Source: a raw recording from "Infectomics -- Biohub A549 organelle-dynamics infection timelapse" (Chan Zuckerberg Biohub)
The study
Live A549 human lung adenocarcinoma cells carrying fluorescent organelle reporters were imaged in 3D over time on Mantis, a correlative label-free and light-sheet microscope. With this marker, uninfected control (well A2) and Zika virus, MOI 5 (well B2) were filmed, 9 fields each.

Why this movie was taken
It is one field of many from well B2 (Zika virus, MOI 5), collected to record organelles during infection; it was not chosen for what it shows. Top panel, fluorescence: green = TOMM20 (mitochondria); magenta = mCherry viral infection sensor. From general knowledge, not the record, such sensors are anchored in the endoplasmic reticulum and move into the nucleus once cut by the viral protease. Bottom panel: label-free phase of the same field, one plane. 55 frames, 30 min apart, from 3 h to 30 h after infection (taking the archive's hours post perturbation as the first frame); 0.186 µm per pixel. Fluorescence is a projection that may not span the cells' whole depth, with gamma 0.7 and fixed contrast; the brightest parts can saturate. Bleaching, drift and focus are uncorrected. Fields of one well can overlap, so they are not independent replicates.

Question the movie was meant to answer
Do sensor signal, mitochondria and cell appearance change over this period after Zika virus is added, and if so when and in which cells?

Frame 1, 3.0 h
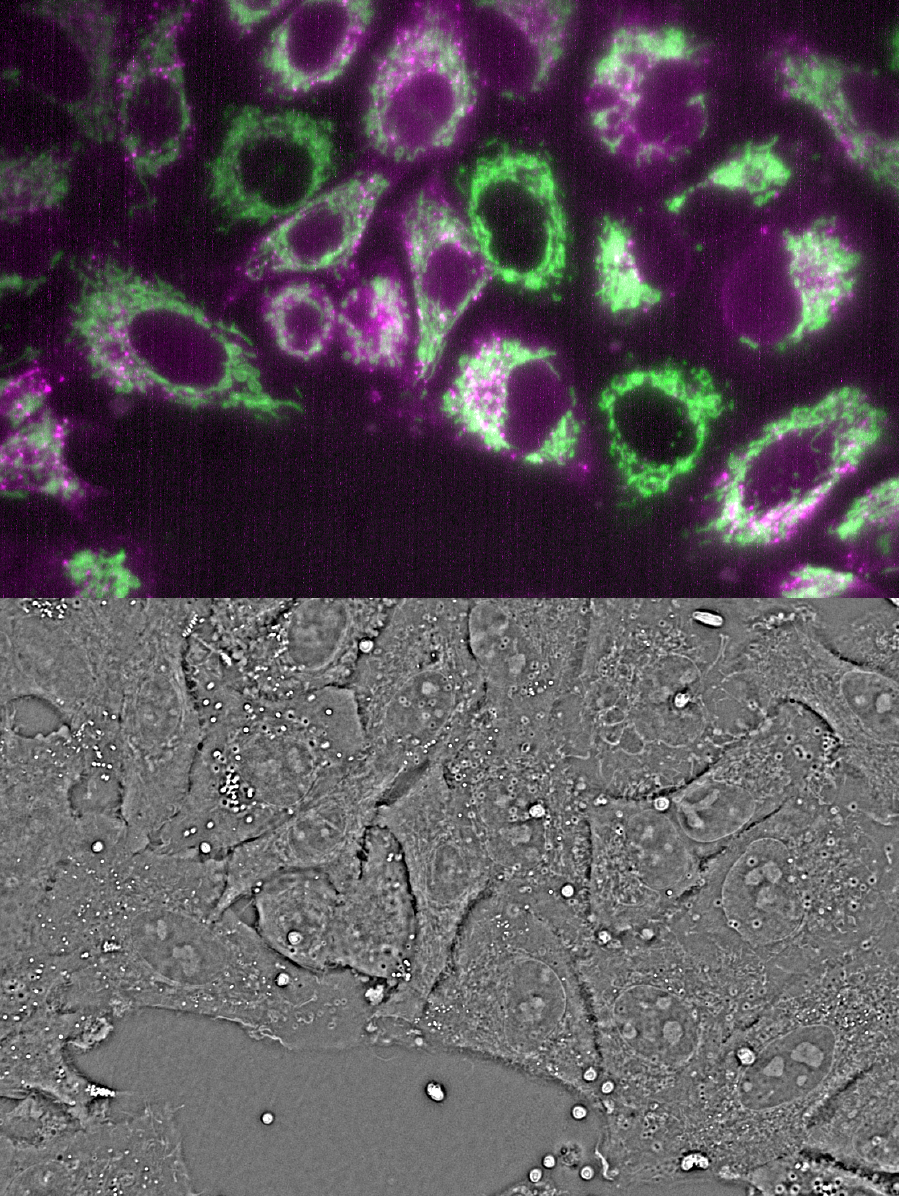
These are A549 lung epithelial cells in a nearly closed sheet, attached to their neighbours and bordering one cell-free gap. TOMM20, an outer-membrane import receptor, marks mitochondria that supply ATP and, through MAVS, relay antiviral RNA sensing. Zika virus enters by endocytosis, and its genome is translated at the ER into a polyprotein that host proteases and viral NS2B-NS3 cut apart. The ER then becomes the site of replication. If the sensor is of the usual type, that protease would release mCherry from the ER into the nucleus, so the test is whether nuclear signal rises over a cell's own starting level.

At 3 h the cells look healthy: they are flat and spread, with smooth nuclear outlines and prominent nucleoli in phase. Mitochondria form dense perinuclear networks, with filaments reaching outward in some cells and a mass on one side of the nucleus in others. Sensor lies mostly in the cytoplasm, partly as puncta that may be aggregates or lysosomes. Several nuclei already carry a faint haze, probably baseline leakage or overlying ER, since little viral protease is expected this early. At least three cells show almost no sensor, so they probably cannot report infection; their mitochondria and shape must be judged instead.

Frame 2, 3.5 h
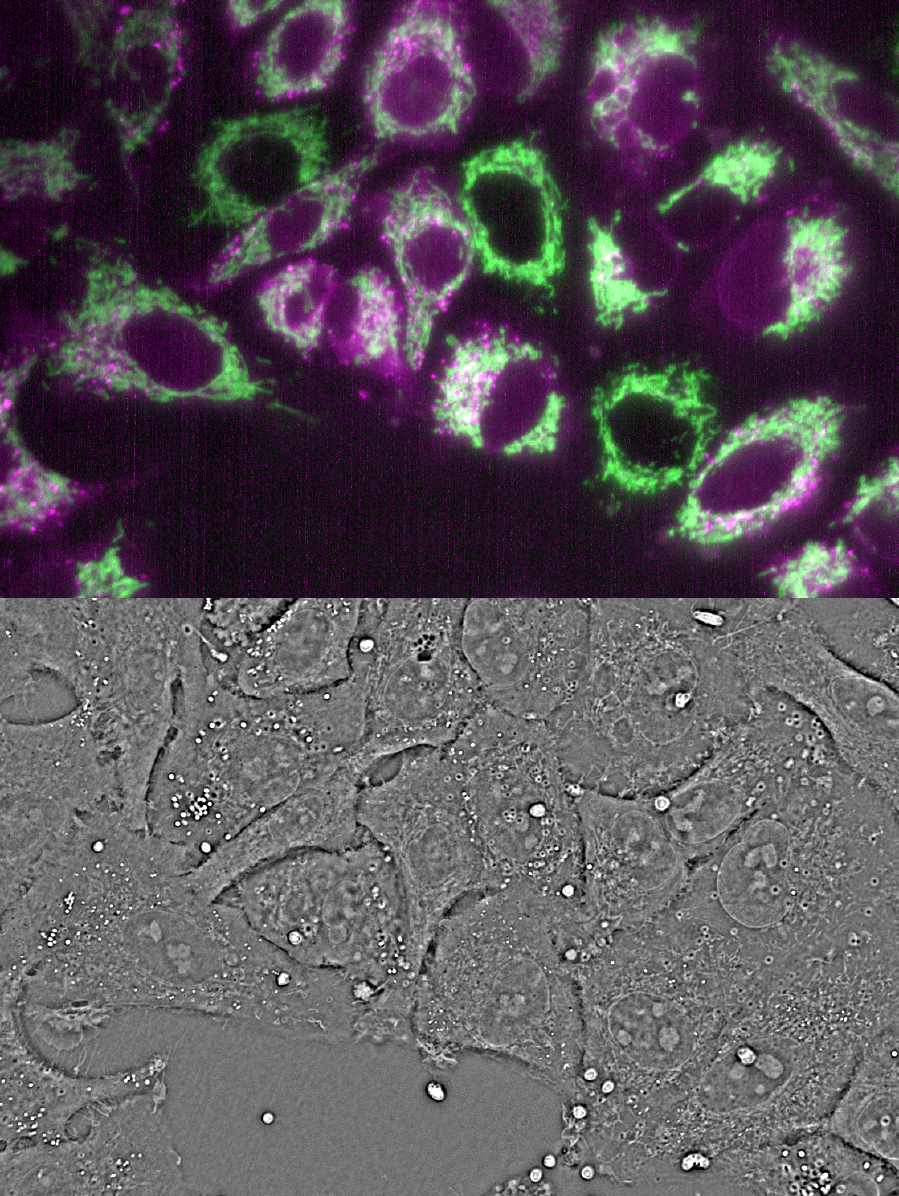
The cells are still doing ordinary housekeeping, with no sign yet that viral protease is cutting the sensor. Nuclear haze stays close to each cell's starting level, and the sensor-poor nuclei remain dark. A thin sensor rim now outlines some nuclei, as expected if the reporter sits in the nuclear envelope, which is continuous with the ER; focus may help reveal it.

Mitochondria reshape and shift within half an hour but stay as filamentous perinuclear networks, consistent with normal fusion, fission and transport along microtubules. The clearest change is in the small neighbouring pair above the gap: the cleft between them closes in phase, they flatten into a broader patch, and their nuclei lie side by side with mitochondria mostly on the outer sides. They are probably daughters of a recent division respreading, though no division was filmed. At one end of the gap, cell edges rearrange and a ruffled margin and narrow protrusion appear, so the border cells remain motile.

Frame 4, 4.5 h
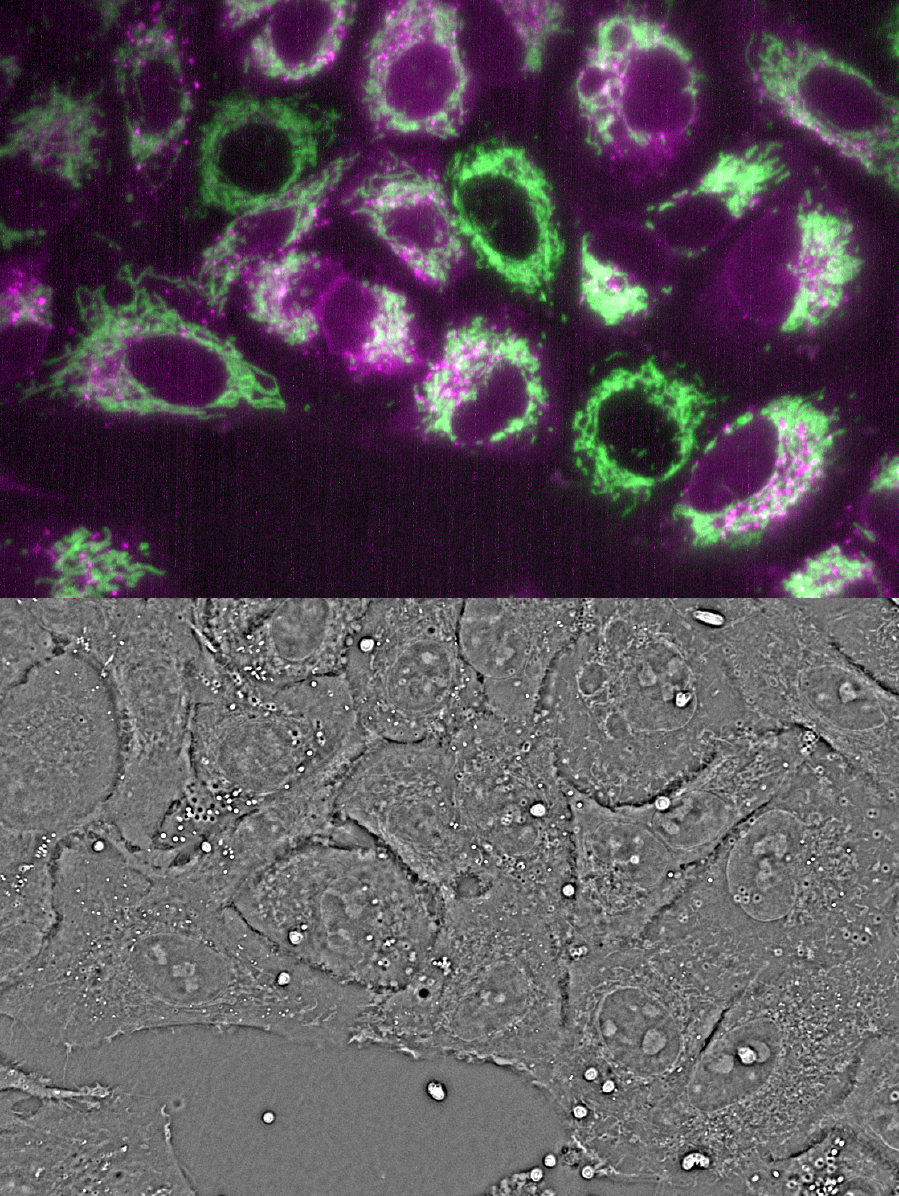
The sheet is rearranging by normal crawling and traction, and no cell yet shows sensor release. Nuclear haze stays near each cell's own baseline, and sensor-poor nuclei remain dark.

The spindle-shaped cell beside the small pair withdraws its tail, and its mitochondria come back with it into a compact perinuclear net. The pair spreads into the freed space. Its two cells, separated by a cleft at 3 h, now share one outline in phase, but each nucleus keeps its own mitochondrial mass and a sensor-rich seam runs between them, so they are most simply two cells whose thin edges overlap. At the far end of the gap, a bordering cell pulls back its protrusion, and the opening lengthens.

Mitochondria move in opposite directions in different cells: one gathers its mass on one side of the nucleus, while another encloses its nucleus more fully. This suggests cell-by-cell transport rather than a shared viral effect. One cell has fewer, clearer round voids ringed by mitochondria and visible in phase. These are probably vacuoles or large endosomes that have merged or swollen; they were already present at 3.5 h, so they cannot be assigned to Zika.

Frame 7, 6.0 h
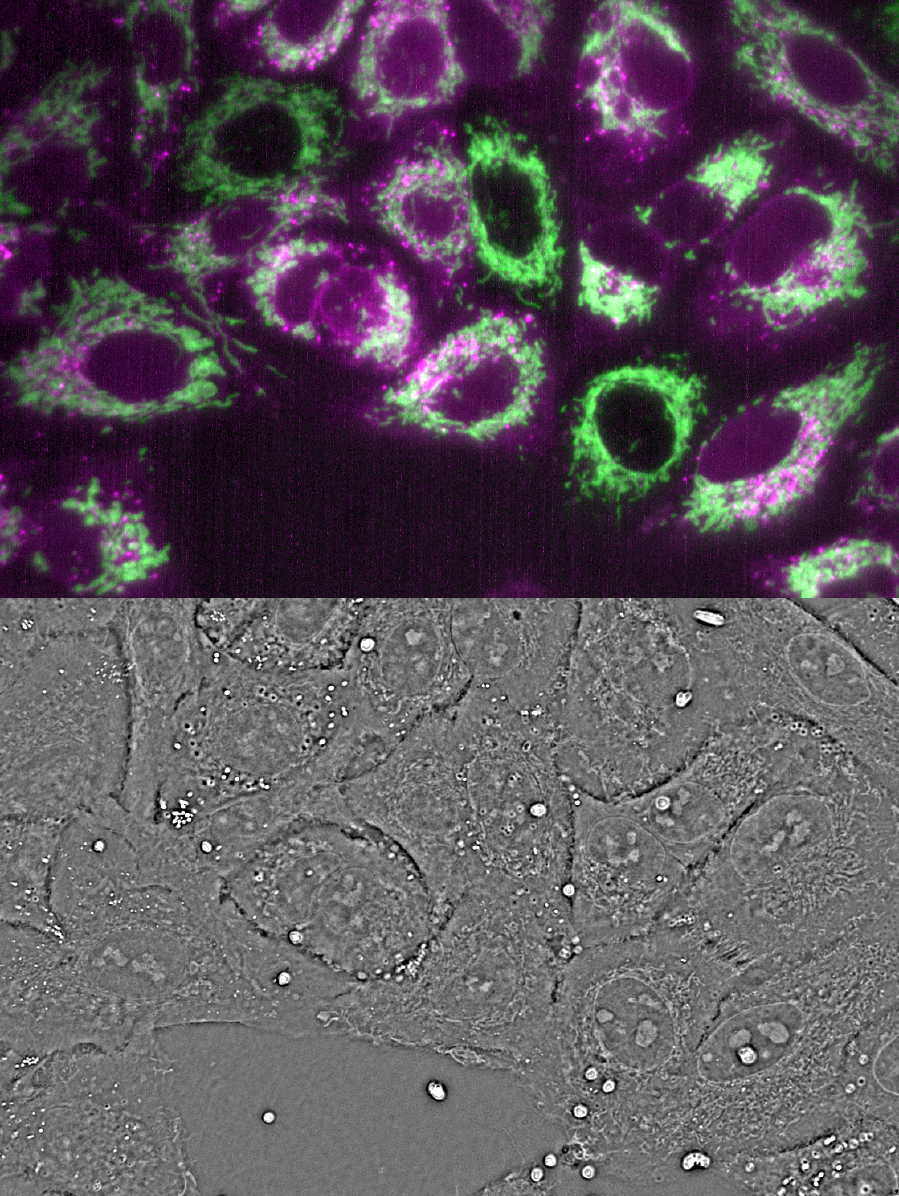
The cells are still repositioning their organelles and edges, and none convincingly releases sensor. Nuclear haze stays near each cell's baseline and sensor-poor nuclei remain dark. At 6 h, infected cells may be making too little viral protease to detect.

The small pair's two nuclei now partly overlap within one phase outline, with mitochondria gathered on their outer sides. A curved sensor-rich seam crosses the overlap, probably nuclear envelope and ER of both cells stacked in the projection. The pair spread from two separate bodies at 3 h, so one cell has probably slid partly over the other; a shared outline alone does not make them binucleate.

The vacuolated cell keeps several round voids through 5.5 h, then most disappear by 6 h and its mitochondria fill in more evenly. Vacuoles probably shrank, emptied or left the focal depth, so this looks reversible rather than progressive damage.

The gap's lengthening at 4.5 h was temporary: by 5 h bordering cells had spread into that end. A cell to the right of the gap sends mitochondria into a lengthening arm, while its neighbour wraps more around its nucleus, all still filamentous.

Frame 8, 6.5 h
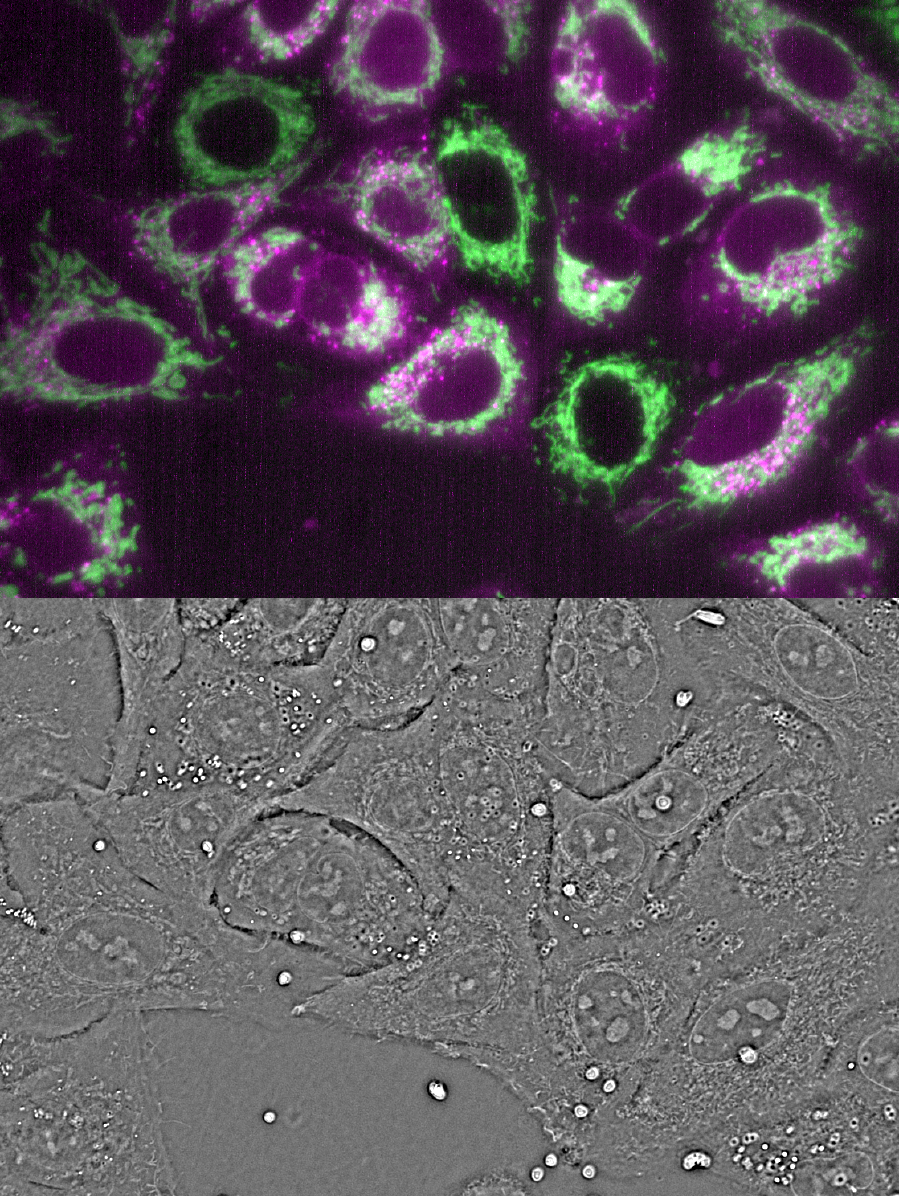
The cells continue to redistribute mitochondria around their nuclei, with no convincing sensor release. Nuclear haze stays near each cell's baseline, and the sensor-poor nuclei remain dark.

In the cell to the right of the gap, thin mitochondria now line the nuclear side that was nearly bare, and a few long filaments reach toward the gap. Its neighbour's mitochondria curve further around its nucleus. This probably reflects microtubule transport through thin cytoplasm; networks remain largely filamentous, with no general fragmentation. Between them and the upper sheet, two touching cells keep their mitochondrial masses at opposite outer poles, perhaps daughters of an earlier division, which was not filmed.

The small pair's nuclei overlap less and lie side by side again within one phase outline, as expected if the two cells slide past each other. The vacuolated cell again shows round mitochondria-free voids, one matched by a ring in phase. Their apparent loss at 6 h was therefore either brief or partly a focus effect.

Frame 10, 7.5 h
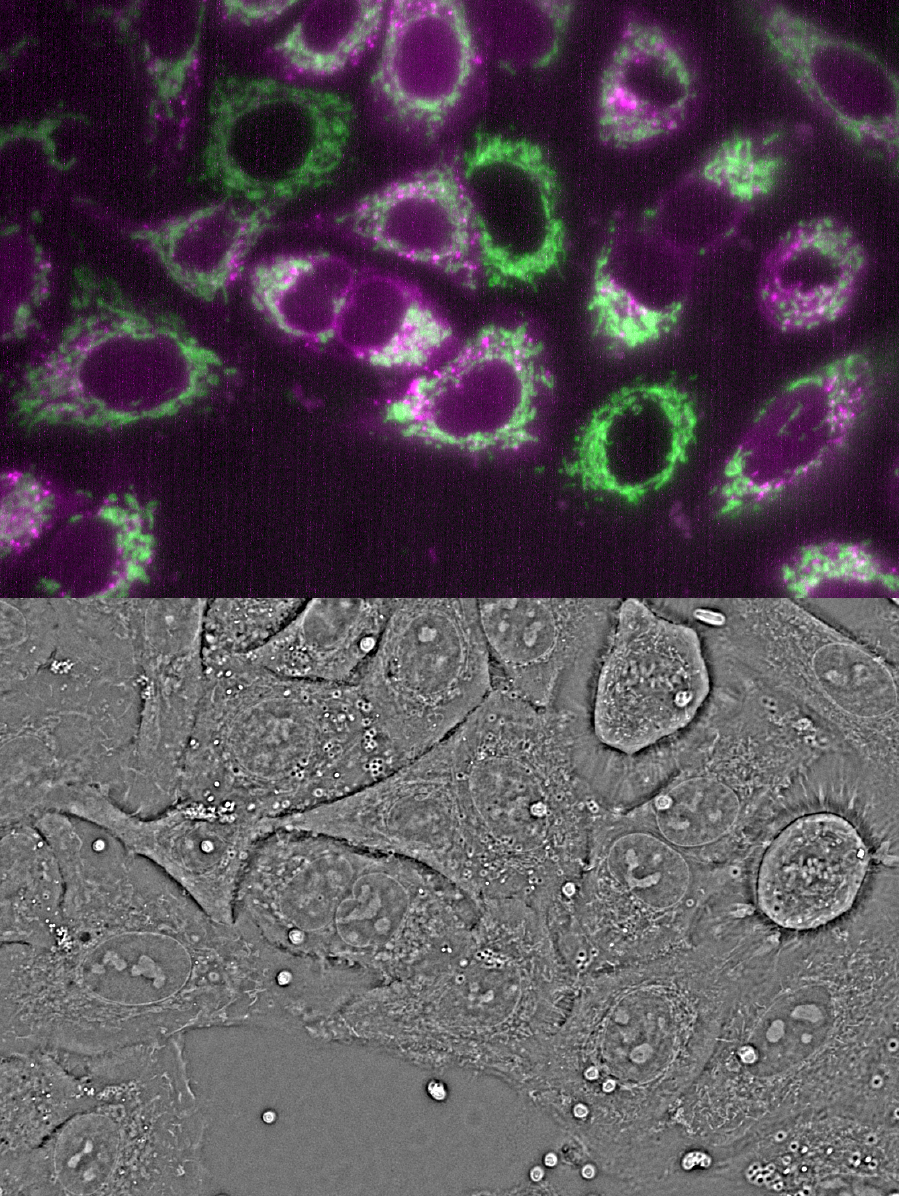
Two cells round up together, most likely entering mitosis: the formerly vacuolated cell at the top and the cell on the right side of the sheet. Both are still flat at 7 h. By 7.5 h they are compact and bright-edged in phase, their nuclear outlines and nucleoli are gone, and rough central material looks like condensed chromosomes. Fine fibres radiate from the right-hand cell, probably retraction fibres holding it to the substrate. In other cells, mitotic rounding combines cortical tension and osmotic swelling with loosened adhesion, and Drp1 fragments mitochondria. Here mitochondria look shorter and more granular around a small dark centre, consistent with chromosomes excluding sensor and organelles. Early virus-induced rounding is less likely, but only division would settle it.

Sensor redistribution in these two should not be read as cleavage, because envelope breakdown mixes the compartments. Other nuclei stay near baseline. To the right of the gap, the neighbour's dense mitochondrial mass thins, and filaments now lie over its nucleus.

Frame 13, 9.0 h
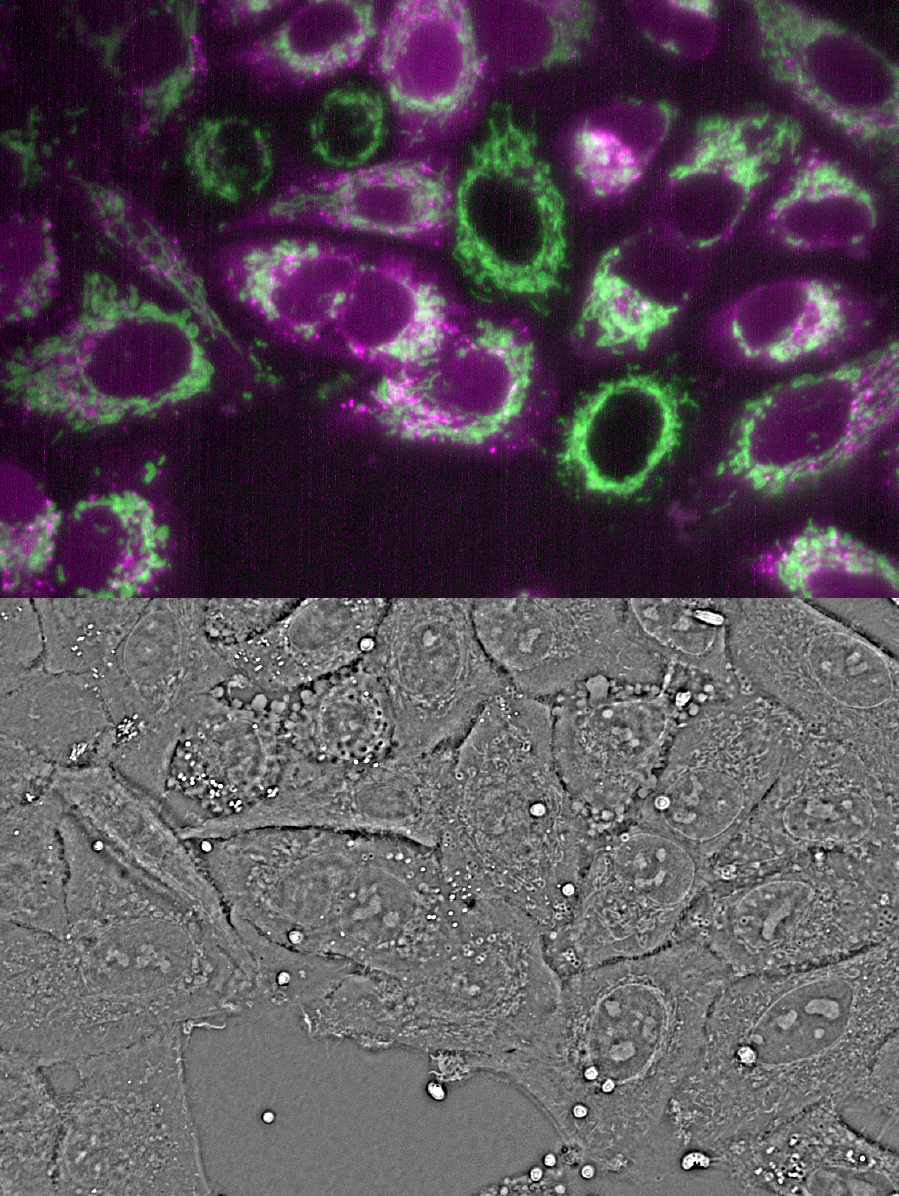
Three cells divide, which settles the 7.5 h question: the two rounded cells were in mitosis, not rounding because of infection. The right-hand cell has split by 8 h, and the top cell is pinched at its waist then and two daughters by 8.5 h. A sensor-poor cell in the upper sheet, flat at 7.5 h, rounds by 8 h and divides by 8.5 h. So several cells still complete mitosis in the virus-treated well, though we cannot say whether these are infected.

The right-hand daughters have respread by 9 h, with nuclei, nucleoli and one-sided filamentous mitochondria restored. The other daughters still bleb at their edges, probably cortical contractility while they re-attach. The sensor-poor pair stays sensor-poor, as expected if expression level is inherited. Daughter nuclei hold only the haze of undivided neighbours, probably sensor trapped or re-imported as envelopes reformed.

Two undivided cells now begin to depart from baseline. Nuclear sensor in the narrow top-edge cell is about 1.4 times its 3 to 7.5 h level by 9 h, and in the large sensor-bearing cell at the gap border about 1.5 times, while sensor over their mitochondria changes little. This is small, but it is the first change in the direction expected of protease release.

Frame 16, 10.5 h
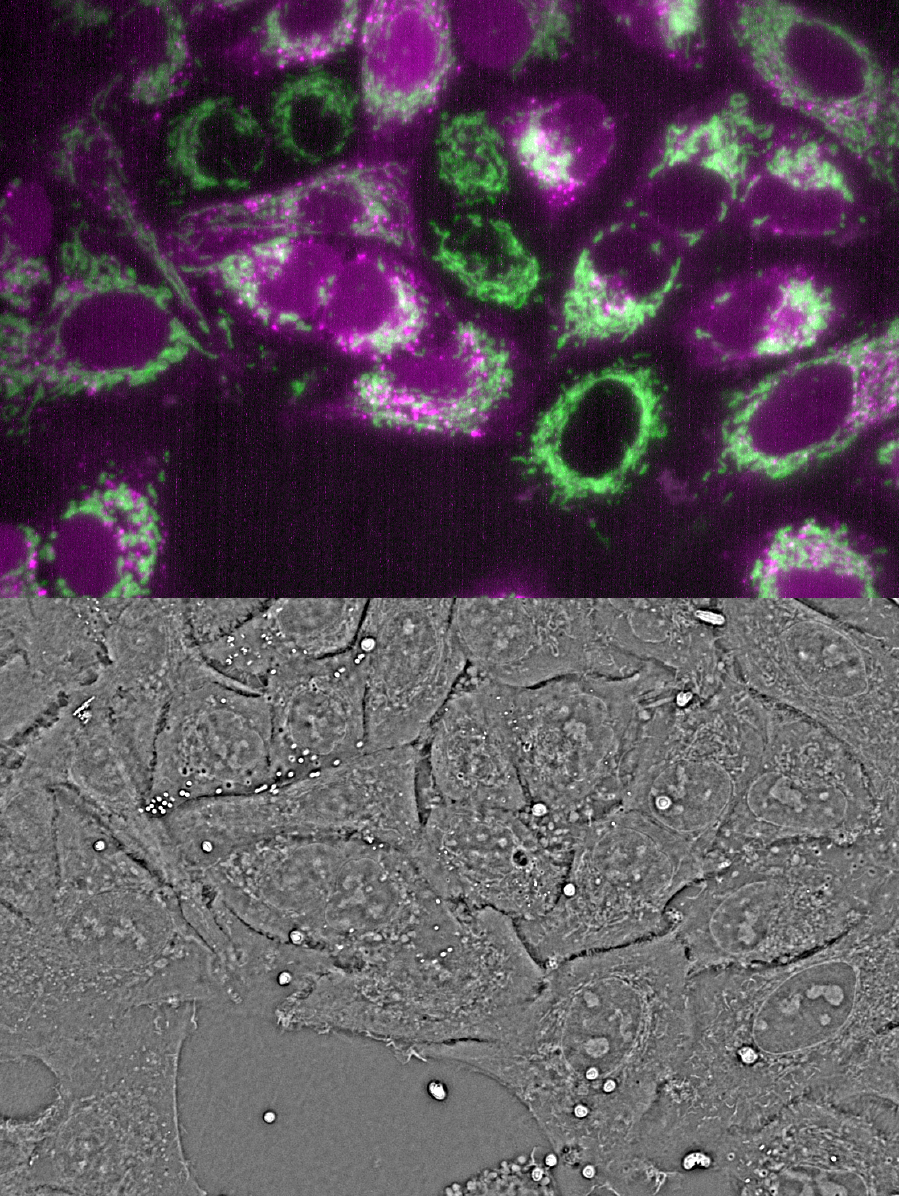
Sensor begins to accumulate in the nuclei of particular cells, as expected if NS2B-NS3 has started to cut it from the ER. The top-edge nucleus rises in every frame and reaches about twice its starting level by 10.5 h, equalling the sensor over its mitochondria. The gap-border cell's nucleus also nearly doubles, and the lower-left cell's starts to rise. Sensor-poor nuclei stay dark and the tapered cell's stays flat, so a general brightening cannot explain it. In cells carrying a comparable ER-anchored reporter, dengue virus moves it to the nucleus from about 8 h [PMC9640912].

Another cell passes through mitosis: the large sensor-poor cell in the middle of the sheet is flat at 9 h, round by 9.5 h and two daughters by 10 h. When rounded, its mitochondria are scattered short pieces around a dark centre, as expected when Drp1-driven fission prepares them for partitioning. By 10.5 h both daughters have flattened and carry longer filaments, consistent with renewed fusion.

The earlier daughters that were blebbing at 9 h have smoothed their edges and respread, which argues against apoptosis. To their lower right, the tapered cell broadens and extends long mitochondrial filaments, probably as it advances into neighbouring space.

